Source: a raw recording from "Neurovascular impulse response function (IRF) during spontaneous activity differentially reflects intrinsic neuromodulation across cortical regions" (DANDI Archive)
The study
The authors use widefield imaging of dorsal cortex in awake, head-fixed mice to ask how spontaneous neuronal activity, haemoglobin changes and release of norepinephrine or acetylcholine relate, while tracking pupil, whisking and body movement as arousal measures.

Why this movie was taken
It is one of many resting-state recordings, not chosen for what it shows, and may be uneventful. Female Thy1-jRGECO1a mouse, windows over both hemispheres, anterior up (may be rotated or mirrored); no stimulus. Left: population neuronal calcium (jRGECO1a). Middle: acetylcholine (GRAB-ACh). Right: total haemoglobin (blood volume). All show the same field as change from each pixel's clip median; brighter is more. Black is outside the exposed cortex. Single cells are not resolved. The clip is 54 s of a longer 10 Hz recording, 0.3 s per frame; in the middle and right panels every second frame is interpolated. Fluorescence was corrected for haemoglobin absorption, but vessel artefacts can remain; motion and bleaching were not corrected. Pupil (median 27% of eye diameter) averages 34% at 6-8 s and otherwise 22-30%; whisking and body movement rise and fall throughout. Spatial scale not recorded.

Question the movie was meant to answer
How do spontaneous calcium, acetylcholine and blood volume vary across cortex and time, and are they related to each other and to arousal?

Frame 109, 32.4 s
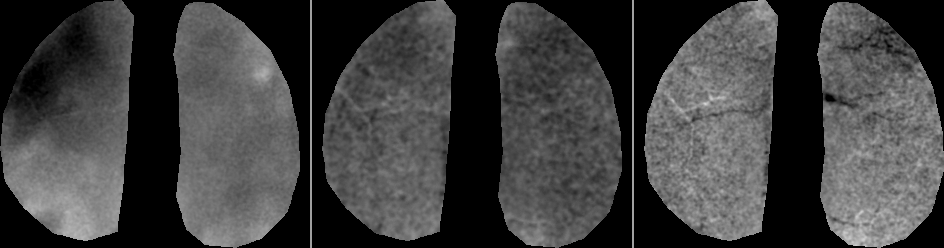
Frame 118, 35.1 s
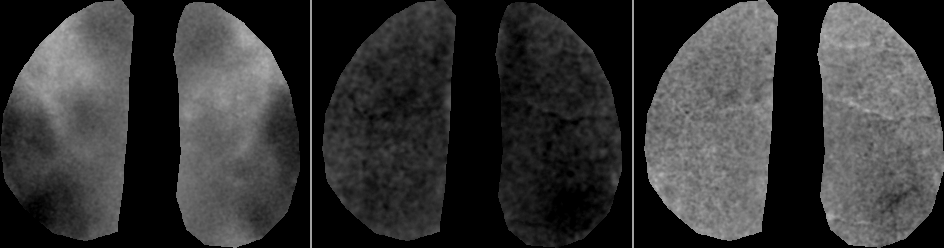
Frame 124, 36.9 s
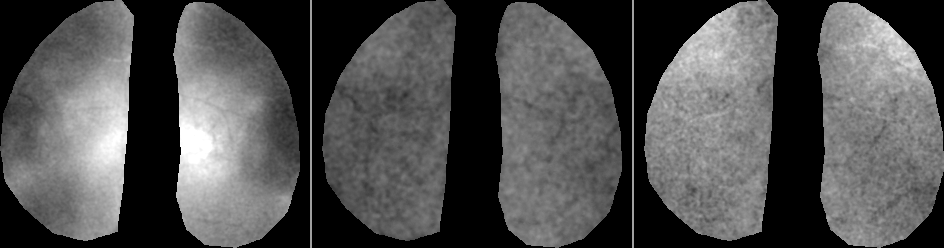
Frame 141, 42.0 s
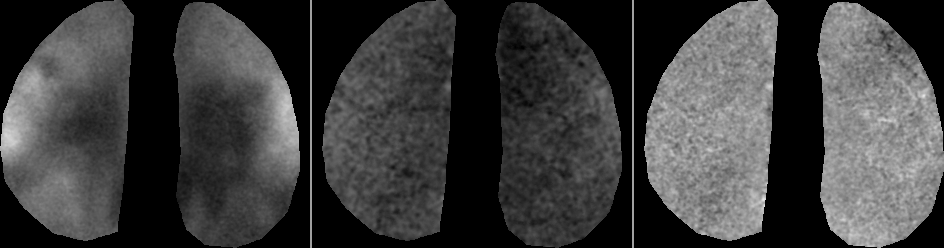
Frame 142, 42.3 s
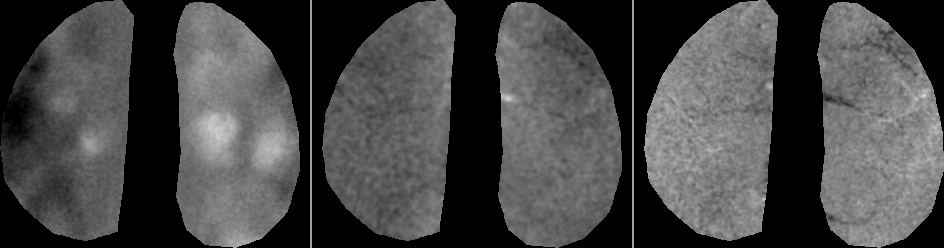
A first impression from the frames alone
Pyramidal networks fall silent in one hemisphere of an awake mouse. Frames: left anterolateral calcium collapses at 32.4 s, most of left lateral and posterolateral cortex at 34.5 s, and left lateral cortex at 42.3 s, while right counterparts stay near median or active. Each change takes about 0.3 s. Established: callosal and shared thalamic input normally keep homologous areas together, and local down states occur in quiet wakefulness. Inference: these may be local down states that escape interhemispheric coupling. In all three cases the left is the silent side, which could mean a real bias, uneven reporter gain or chance.

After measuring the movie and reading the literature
Brief one-sided calcium dips are mostly ordinary
In a resting mouse, patches of outer cortex sometimes dim for under a second on one side only; two of the three cases picked are clearly one-sided, such dips occur on both sides in all five two-sided movies, and the known loose coupling of outer cortex explains much but not all of them, while actual silence of neurons was not measured.

The two sides of the mouse cortex usually rise and fall together, so a region that dims on one side alone stands out. The decisive test of 'networks fall silent', spikes or LFP during a dip, cannot be run here; zero in this movie is the clip median, not silence.

What is seen: two of the three named events are clearly one-sided. At 32.4 s left anterolateral calcium drops from +0.6 to -4.1% dF/F in one frame while its partner stays at -0.1%; at 42.3 s the values are -3.5 and +0.6%. Both hold for 25 placements of the mirror axis. The 34.5 s event is partly shared, since right posterior cortex is dark too.

The left is not always the dark side: 33.9 s is right-only, and main has 36 left-only and 23 right-only dips. A left bias does survive normalising in this clip, but not in the same mouse's other recording, and another mouse's movie leans right. One-sided dips occur on both sides in 5 of 5 bilateral movies.

The asymmetry as a whole looks neural: calcium differences between sides lead blood-volume differences by about a second in 5 of 5 movies. For dips alone this holds clearly in 3 of 5, and single events disagree: it follows 109 and 114, not 142 or 116. GRAB also differs between sides shortly after 109, 114 and 142, from acetylcholine or residual contamination, so an optical contribution is unlikely but not excluded.

Most of it follows from coupling. Homotopic correlation falls towards lateral cortex in 5 of 5 movies, and surrogates that keep coupling and amplitudes reproduce 37-89% of the loose one-sided area. Against a complete account, 9 of 20 uncorrected tests exceed surrogates. Changing arousal could do this. Asymmetry is commoner when the mouse moves less, yet the 32-34 s events fall in a bin with strong movement. Two separate calcium levels, as a down state might give, were found at only 3 of 134 lateral sites in this movie; the test would miss rare dips and was often positive in three other movies, for reasons not examined.

Processing may contribute: every third 10 Hz frame is shown, so a brief lag between sides could pass for a one-sided dip, and the clip median sets zero.

The nearest paper, Shimaoka and colleagues, already shows calcium symmetry falling with distance from the midline (PMC6510533); local slow waves in awake mice are also known (PMC4686423). New here is only a count of single dips and their modest excess. The record does not mention them; the source paper was not found. I conclude: true one-sided troughs, mostly ordinary, mechanism untested.

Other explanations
1. Local OFF/down states escaping callosal coupling. The required test, simultaneous spikes or laminar LFP, cannot be run here. For: local, sub-second; 9 of 20 surrogate tests in excess. Against: two separated calcium levels at only 3 of 134 lateral sites in main and 8 of 134 in 754, although the test finds 94 of 100 simulated 20% dips at 4 SD and 68 of 100 at 3 SD; rarer dips would be missed. It was positive at 72 of 140 (751), 37 of 144 (738) and 17 of 104 (889) sites; I did not check whether those are bright bursts. Events 109 and 142 fall in bins with movement. About 25% for true OFF periods in some dips; compatible with the main reading.
2. Stable left bias. For: survives normalising in main (2 tests). Against: 754, same mouse, none; 751 opposite. About 10%.
3. Unequal reporter gain. Left SD is 9-13% larger in both recordings of this mouse. It cannot create a dip in one side only. Contributor about 40%; sole cause under 5%.
4. Optical, motion or haemoglobin-correction artefact. Against: at onset of 109 GRAB does not differ (dip side +0.14) while calcium differs by -4; midline-vessel signal is unremarkable at 109, 114, 116, 142 (31st, 30th, 55th, 26th percentile). For: GRAB is lower on the dip side at 0.3-0.6 s after 109 (-0.99), at 142 (-0.84 at +0.3 s) and at 114 (-1.12), but higher at 116; on average it is lower by about 1.6-2.6 null SD in 4 of 5 movies, of which 751 (-0.24; null -0.06±0.07) is clearest and main (-0.10; null 0.01±0.06) weaker. This may be acetylcholine, residual haemoglobin or bleed-through; no calcium-insensitive channel exists. The vessel index also correlates with one-sided area (rho 0.20-0.39 in 4 of 5). About 8%.
5. Sampling: every third 10 Hz frame. A faster trough with a small left-right lag could look one-sided; the raw 10 Hz data were not available. About 20% contributor.

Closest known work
Nearest: PMC6510533 (opened; Shimaoka 2019). Same: awake-mouse widefield calcium, bilateral and unilateral components, correlation falling with distance from midline (rho -0.42). Left as new: only a count of single one-sided dips and their modest excess over a coupling null.
PMC10592480 (opened): Thy1-jRGECO1a mice; visual cortex less symmetric, anterolateral frontal more symmetric, at rest than in locomotion. Differs: correlations, not events.
PMC5174115 (opened): reviews mirrored slow waves and their dependence on the callosum (Mohajerani 2010, not opened).
PMC4686423 (opened): induced one-sided slow waves with spiking OFF periods in awake mice; cites local sleep. Differs: induced, with spikes.
PMC12632314 (opened): induced unilateral OFF periods in wake; cites spontaneous local sleep.
PMC7758068 (opened): head-fixed mice often sleep with open eyes; bilateral neural correlation lowest in wake.
PMC7363462 (abstract only): callosum needed for cross-hemisphere slow waves in humans.

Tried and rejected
- Left bias as a trait of the animal: present in main, absent in its other recording.
- Dips fully explained by covariance: my first wording; rejected after checks.
- 'GRAB shows no matching asymmetry': my first wording; withdrawn after a check, which shows one after three of four events.
- Misplaced mirror axis: rejected for 109 and 142.
- Duplicate frames or clipping: rejected.
- Failed scripts: a check (import) and a check (no output), rerun as checks.
- Limits: 54-s clips, clip-median zero, 0.3-s sampling, smoothing, no atlas, uncorrected p values, surrogates that assume stationarity.

